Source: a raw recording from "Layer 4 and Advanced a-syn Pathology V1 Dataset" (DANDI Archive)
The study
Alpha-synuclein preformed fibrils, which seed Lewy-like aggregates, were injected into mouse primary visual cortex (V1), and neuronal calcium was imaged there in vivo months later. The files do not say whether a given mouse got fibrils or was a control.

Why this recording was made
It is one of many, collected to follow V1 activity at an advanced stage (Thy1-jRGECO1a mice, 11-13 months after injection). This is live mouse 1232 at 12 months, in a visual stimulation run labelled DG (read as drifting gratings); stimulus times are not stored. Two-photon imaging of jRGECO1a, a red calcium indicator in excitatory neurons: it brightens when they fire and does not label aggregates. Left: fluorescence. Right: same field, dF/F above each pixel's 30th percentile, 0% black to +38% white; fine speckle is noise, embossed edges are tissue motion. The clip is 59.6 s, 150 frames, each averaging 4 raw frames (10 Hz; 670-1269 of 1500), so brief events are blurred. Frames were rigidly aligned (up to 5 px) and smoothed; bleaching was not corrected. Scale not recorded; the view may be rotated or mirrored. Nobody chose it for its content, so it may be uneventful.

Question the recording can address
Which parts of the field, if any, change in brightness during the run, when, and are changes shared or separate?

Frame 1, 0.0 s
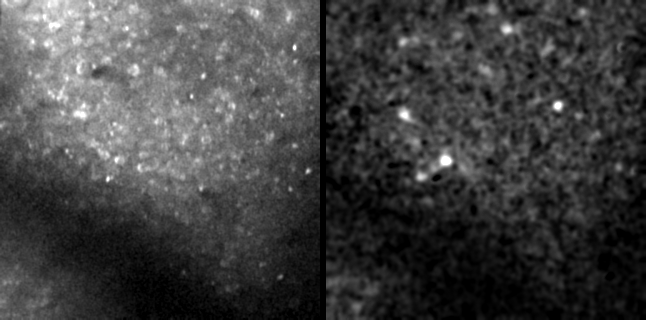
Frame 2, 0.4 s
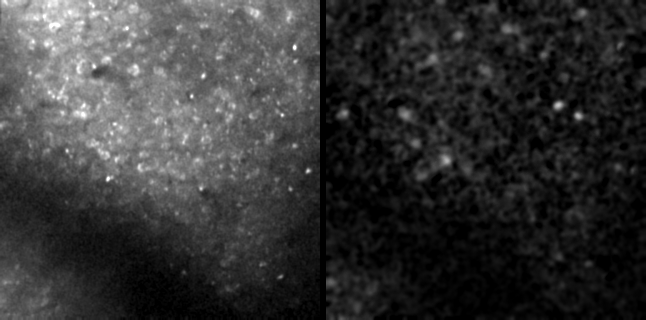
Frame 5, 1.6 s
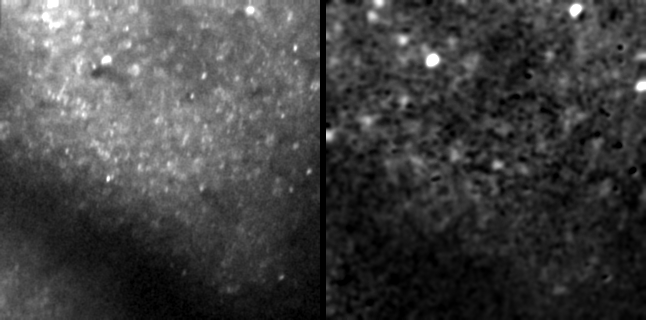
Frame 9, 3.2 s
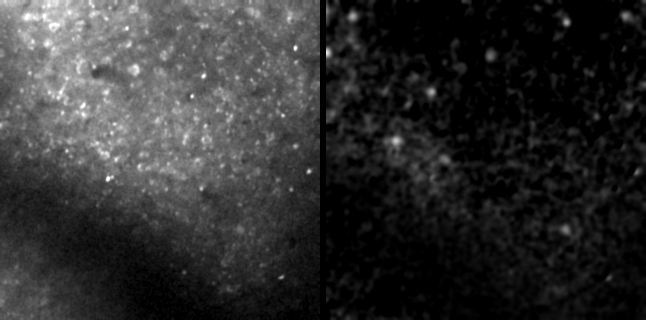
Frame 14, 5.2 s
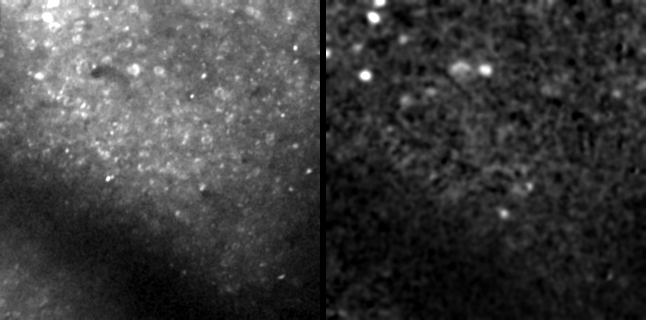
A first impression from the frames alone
A 4 s clock with 12 s and 32 s pattern returns, suggesting a repeated eight-step stimulus order. Seen and measured in the notes: active sets resemble each other at lags of 4, 8, 12, 20, 32 and 44 s. Eight 4 s steps in a fixed order, with two steps of one orientation 12 or 20 s apart, would give this pattern. Inference: the missing stimulus schedule may be partly recoverable from the tissue itself, which would make the untimed dataset more useful.

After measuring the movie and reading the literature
A hidden 4-second stimulus beat, and repeating cell groups
Although the stimulus times were not saved, cells in all five grating movies follow a 4-second beat, and in two recordings of one mouse similar groups of cells return after 12, 20 and 32 seconds, which suggests a fixed order of gratings but does not prove it.

The test that would settle this, predicting active cells in unseen repeats of the full run, cannot be made: the clip holds 15 steps, under two 32 s cycles, and no stimulus log exists.

What is seen. Active sets resemble each other at every multiple of 4 s, more at 12, 20, 32 and 44 s than at 16, 24, 28 or 36 s. The observation is confirmed. The 4 s line is clear in 146 of 370 cell-sized regions here, in 22-36% in the four other grating movies, and at chance (10%) in the one spontaneous movie. A cell that responds in one step responds again eight steps later 2.4 times more often than its own and the step's rates predict (83 cells, z 5.2), in 7 of 7 step pairs. That supports a fixed, repeated order in this recording.

How far it extends. The 32 s return repeats in 1 of 4 other grating movies, a second field of the same mouse at the same age. It fails in the 11-month run and in both other mice. A rotation of 3/8 cycle per step is robust in 3 of 5 grating movies, from two mice, and weak in two.

What is inferred. Only 3/8 of a cycle stands out in the step spectrum, and removing it leaves no significant 32 s return. Steps of constant 67.5 degrees reproduce this in 39 of 40 simulations at one response strength, arbitrary fixed orders of eight in none; at a weaker strength the match drops to 9 or 0 of 40. So constant rotation is favoured over the reader's eight arbitrary steps with orientation pairs, but not shown. If right, 12 and 20 s return a neighbouring orientation.

Could processing make it? Averaging four frames and 1-2-1 smoothing blur events over about a second but cannot create a 4 s or 32 s period, and the spontaneous movie, processed alike, has none. Choosing 60 s of 150 s limits the evidence to one full repeat for most steps. My own short baseline filter inflated the first step similarities (.26, a check, against .03 without it); the cell-level test did not use it. Onset windows were tuned after the first look, so all ten are reported. Light leak may add to whole-field brightness.

Evidence against: lag 5 alone is not significant at cell level; template decoding is 3 of 7; removing two leading components abolishes the filtered lag-8 excess.

Recovering grating identity from population similarity is known (PMC11015011). Nothing here bears on alpha-synuclein; ordinary tuned responses to a regular stimulus suffice. The use is practical: partial re-timing of an untimed dataset.

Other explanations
1) First reader's version: eight directions in some fixed order with same-orientation steps 12 or 20 s apart. For: lags 3 and 5 sum to 8. Against: arbitrary orders matched the main movie in 0 of 40 simulations at each setting. But selected orders with most power at 3/8 (3.2% of all orders) matched in 6 of 40, and at amplitude 2.5 arbitrary orders lost their residual in 19-30 of 40, so p .15 for the residual cannot exclude it. About 30%.
2) Eight directions stepped by 135 degrees: predicts 2/8 power (1.42-2.08); observed 1.13. About 4%.
3) Random or block-shuffled order. Simulated blocks gave the lag-8 signature in 0-5% of runs; observed z 5.2. About 10% for mouse 1232 at 12 months. Not excluded in 1165, 1223 or the 11-month run, where lag 8 is not above chance at most onsets.
4) Ongoing 10.7 s rhythm (vasomotion, arousal): would give peaks at 10.7 and 21.3 s. Peaks lie at multiples of 4 s and spontaneous run lacks it, but that is one movie of another mouse. About 6%.
5) Screen light in the detector: whole-field 4 s modulation scales with local brightness (r .81) but has a positive intercept and is present in the darkest tissue, so some leak is possible. It cannot select different cells.
6) Motion: one step dominates the first component of the other 12-month movie; steps were equalised afterwards.
7) Processing: see full report.

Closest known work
Nearest: PMC11015011 (opened at passages). It clusters mouse V1 two-photon activity vectors by similarity alone, without stimulus information, and the clusters match drifting grating directions. Same: stimulus identity read from population similarity. Differs: random order with known times; no inference of a missing schedule. What is left as new is only the estimate of the 4 s period and a likely order for this untimed dataset.
PMC6181368 (opened at passages): Thy1-jRGECO1a lines, V1 cells tuned to gratings in 8 directions; no order inference.
PMC7092962 (opened at passages): mouse V1 gratings in 8 or 16 directions; timing differs.
PMC8643497 (opened at grating/visual/stimulus passages): cortical calcium imaging after striatal fibril seeding; those words appear only in its references.
PMC8397766 (abstract only): stable V1 grating responses across sessions.

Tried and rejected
Onset-rise tests at 4 s: main p .04, 1223 p .27 (not significant), spontaneous p .10; the lag profile and the spectral line were clearer. First cell-level run at onset 3.1 s found no lag-8 return in the second 12-month field (ratio .99, z -.03); earlier onsets gave z up to 3.9, so onset was chosen after seeing results, and a check now reports all ten onsets. In the first, filtered period scan, removing PC1 cut lag 8 from .32 to .12 (p .05), and removing two components abolished it (-.01, p .54), leaving periods 4 and 12 (p<.01) instead. Matching cells between the 12-month runs: fields differ. Aligning step matrices between movies by absolute time: main and the second field correlate at all offsets (.31-.72), nothing left once the lag profile is removed. First simulation too weak to find planted orders; replaced by checks. The reader's half-and-half test on the full run, and the same mouse's spontaneous run, are not possible with these files.

